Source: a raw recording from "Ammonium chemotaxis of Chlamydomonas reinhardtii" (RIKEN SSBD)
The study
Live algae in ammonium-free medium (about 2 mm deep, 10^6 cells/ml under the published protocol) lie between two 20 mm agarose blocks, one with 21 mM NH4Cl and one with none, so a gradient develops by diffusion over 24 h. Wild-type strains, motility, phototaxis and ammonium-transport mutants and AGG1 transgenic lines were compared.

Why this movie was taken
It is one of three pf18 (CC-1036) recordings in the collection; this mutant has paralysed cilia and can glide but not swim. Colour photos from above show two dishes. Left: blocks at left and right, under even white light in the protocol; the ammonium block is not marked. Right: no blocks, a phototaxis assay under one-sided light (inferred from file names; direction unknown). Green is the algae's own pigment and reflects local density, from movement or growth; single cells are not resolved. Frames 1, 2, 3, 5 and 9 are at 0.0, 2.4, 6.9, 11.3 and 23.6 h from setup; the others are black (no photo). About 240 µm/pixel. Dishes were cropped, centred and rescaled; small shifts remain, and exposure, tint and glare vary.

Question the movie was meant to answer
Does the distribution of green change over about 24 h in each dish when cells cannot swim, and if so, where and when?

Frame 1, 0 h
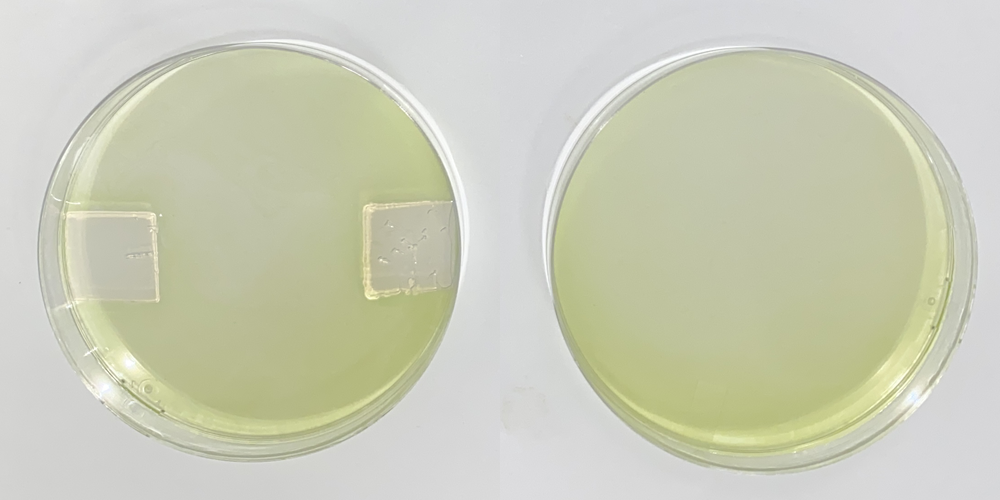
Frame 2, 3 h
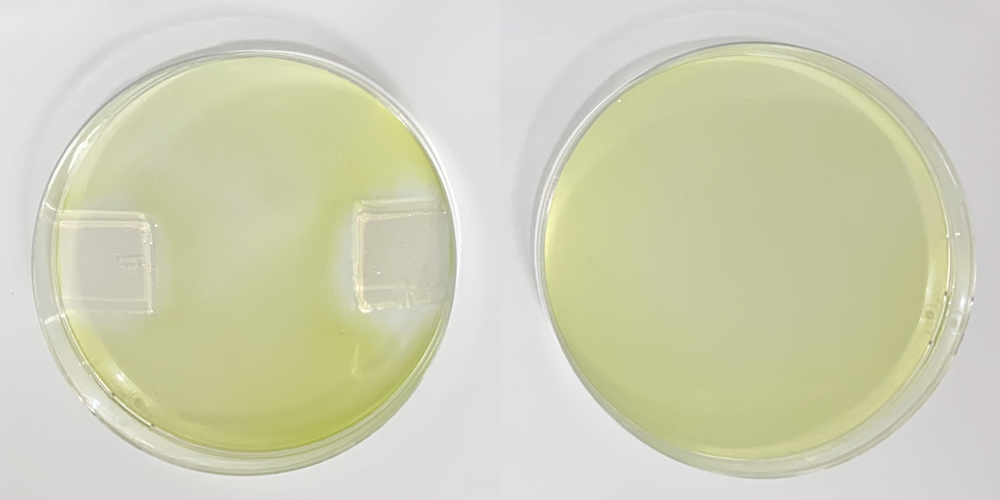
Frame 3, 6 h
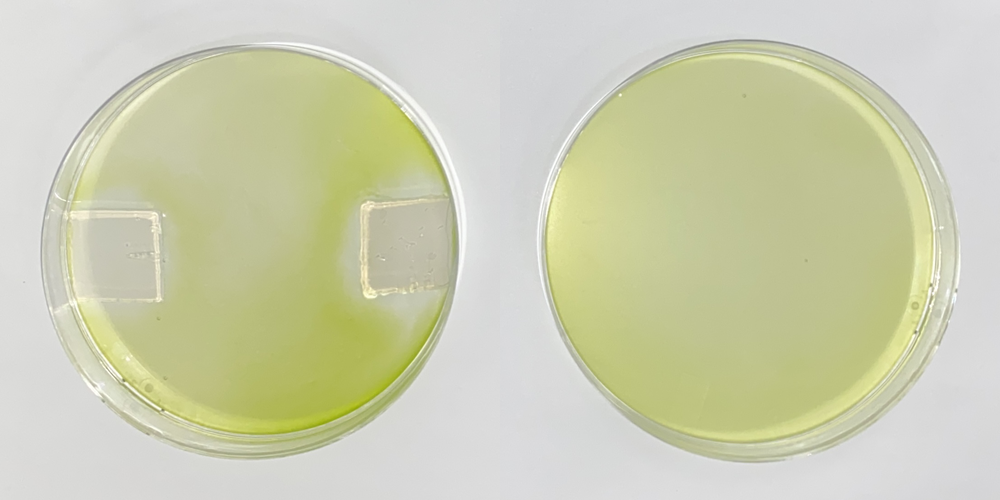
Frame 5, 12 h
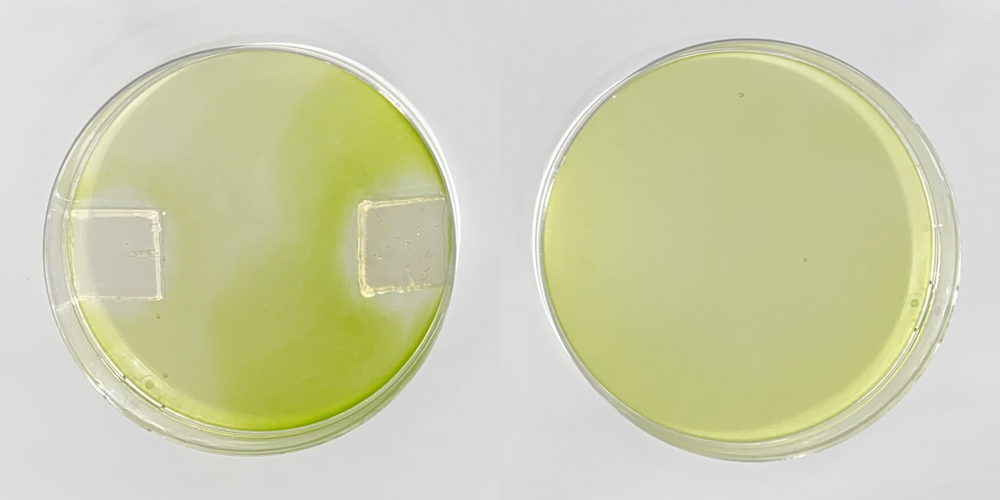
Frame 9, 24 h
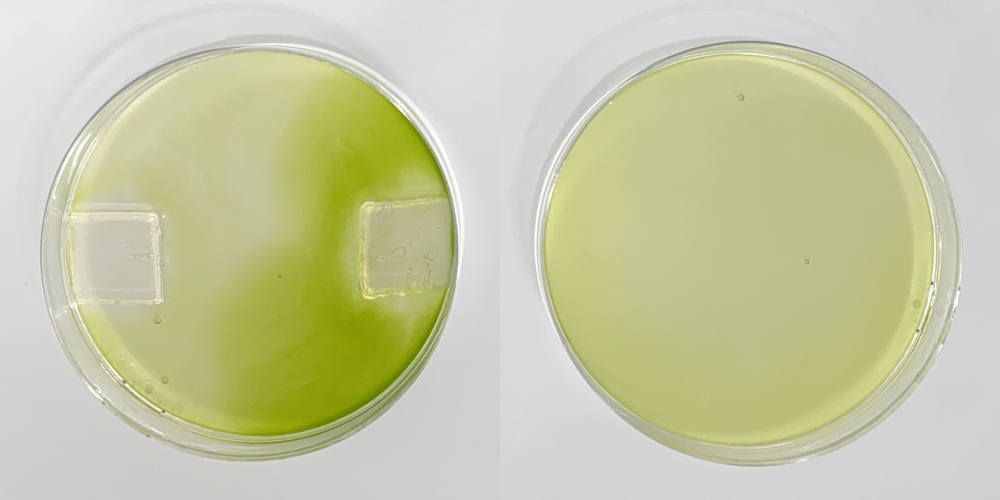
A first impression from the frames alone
Non-swimming cells clear from around both blocks within 2.4 h, then the zones keep their width. Seen: no clear zone at setup; pale zones around both blocks at 2.4 h, wider at the right block, with a greener band beyond; similar width at 6.9 h. Known: pf18 cannot swim, and ammonium and chloride diffuse at nearly equal rates, so the electrical part of salt-gradient drift should be small for NH4Cl. Inference: density-driven flow while the cells were settling is the better candidate, with the right block's extra salt widening its zone. The early stop suggests that the flow weakened or that cells became fixed to the floor; Chlamydomonas cilia are known to adhere to surfaces in light. This passive 'repulsion' would be superimposed on any chemotaxis readout in this assay.

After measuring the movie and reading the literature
Non-swimming algae clear around both agarose blocks
In five of five dishes, algae that cannot swim left a pale margin roughly 4 to 7 mm wide around both agarose blocks, with and without ammonium, by the first photo after setup; swimming cannot be the cause, and moving liquid is a plausible but untested one.

The cause of these clear zones is untested: no dead cells, no beads, no imaged flow, no photos before 2.3 h. What is secure is the pattern.

Chlamydomonas that cannot swim cleared from around 10 of 10 agarose blocks in five dishes, three pf18 and two pf14, by the first photo after setup. In the main dish there is no dip at setup, and at 2.4 h the pale margins are about 3.6 mm (left) and 5.3 mm (right), with greener medium beyond. The same pixels in the paired block-free dishes show nothing, at any time, so cropping, glare or colour handling is an unlikely source. One of eight blocks photographed at setup already had a mild dip (0.82).

Do the zones keep their width? To within about 1 mm. Left zones did not change between the first two post-setup photos in four of five dishes; right zones narrowed in two and widened in three. Hand-placed edges alone can shift a width by 1 mm, and a different threshold makes the main left zone widen later.

The first reader's explanation is only partly supported. A block without ammonium clears too, so ammonium is not needed. Liquid movement sweeping settling cells is plausible: three outlines are wedge-like or lopsided, estimates allow millimetre shifts, and the source paper's dye spread needed a diffusion coefficient 32 times the published one, which the authors attribute to imaging. But salt cannot drive flow at the sink block, made in the same medium as the cells, and the greening block has the narrower zone in one of five dishes. My mass budget did not show that the missing green reappears in the band. Dish handling, cell loss and directed gliding remain open. I put liquid movement of any kind at about 55% and density-driven flow at about 25%.

The source paper uses these strains as controls defective in chemotaxis; the passages read do not discuss the zones, though its photos probably show them and its index region contains them. My test of bias in that index gave no constant direction. The nearest known result is clearing around plugs by non-motile Helicobacter, where plain plugs did not clear and zones kept growing. This is a new case of a known pitfall. Fixed cells with two ammonium-free, room-temperature blocks, filmed from the side for the first hour, would decide it.

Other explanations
1. Sloshing or scour when dishes were placed or moved for photos (about 20%, part of the 55%). For: lopsided shapes, both blocks. Against: later handling did not widen zones consistently.
2. Thermal flow from blocks stored at 4 C (about 10%, part of the 55%). Acts at both blocks, but a 2 mm gel should warm in about a minute, before most cells settle.
3. Cell loss or bleaching near the gel (about 15%). For: the mass budget has too little surplus at 6 of 8 blocks. Against: the right zone in main later regains green (0.143 at 6.9 h, 0.523 at 23.6 h).
4. Directed gliding away from agarose (about 12%). pf18 can glide, and about 0.5 um/s net would do. No dead-cell control, so not excluded.
5. Diffusiophoresis or gel exclusion (about 10%). Against: millimetre scale, no intended salt gradient at the sink.
6. Optical or processing artefact (about 5%): see the null; cropping, rescaling and colour ratio are shared with the block-free dishes, which show nothing.
Remainder: unknown.

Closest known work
PMC2857857 (opened): non-motile and non-chemotactic Helicobacter pylori form clearing zones around chemical plugs; a non-chemotactic but swimming Shewanella mutant shows apparent accumulation. Same: clearing around a gel plug without motility. Different: bacteria; the plain buffer plug did not clear, the zone kept growing, no ring of cells, cause not found. What is left as new here: in paralysed algae the ammonium-free block clears too, early, without consistent later widening.
PMC10319813 (opened in part): same dishes and strains; clearing not described in passages read.
PMC11621555 (opened by keyword): pf18 in agarose-gated lanes, reduced chemotaxis; no clearing in passages read.
PMC12021028, PMC7759384 (abstracts only): ciliary surface adhesion.

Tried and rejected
Mass budget, went against simple redistribution. On-axis surplus was 7-47% of the deficit. In two dimensions (0-6 against 6-14 mm from the block, scaled by dish-centre gain), band/near was -0.24 and 0.13 (main left, right), 2.04 and 0.10, -0.42 and 0.68, 0.35 and 1.43: the 6-14 mm annulus lost green relative to the centre at 2 of 8 blocks and over-gained at 2 of 8. Glare and uneven starting density make this a weak test, but it does not close.
Salt widening the source zone: fails in 1 of 5 dishes.
Index with my ROI, assuming right = source: 0-5 mm below 5-10 mm in main (2.4 h 0.79 against 1.02) and pf18 11_22 (24.7 h 0.99 against 2.20), but above it in pf14 11_22 (24.6 h 2.11 against 1.72) and pf18 11_23 (25.4 h 1.58 against 1.41). No constant bias.
First profile script failed, replaced by a check. Searches on convection and gel exclusion found no direct precedent.
Raw-data handling: each dish was cropped, centred and rescaled, so widths in mm are nominal and small frame-to-frame width changes could come from it; it cannot create a zone beside blocks but not in the paired dish.

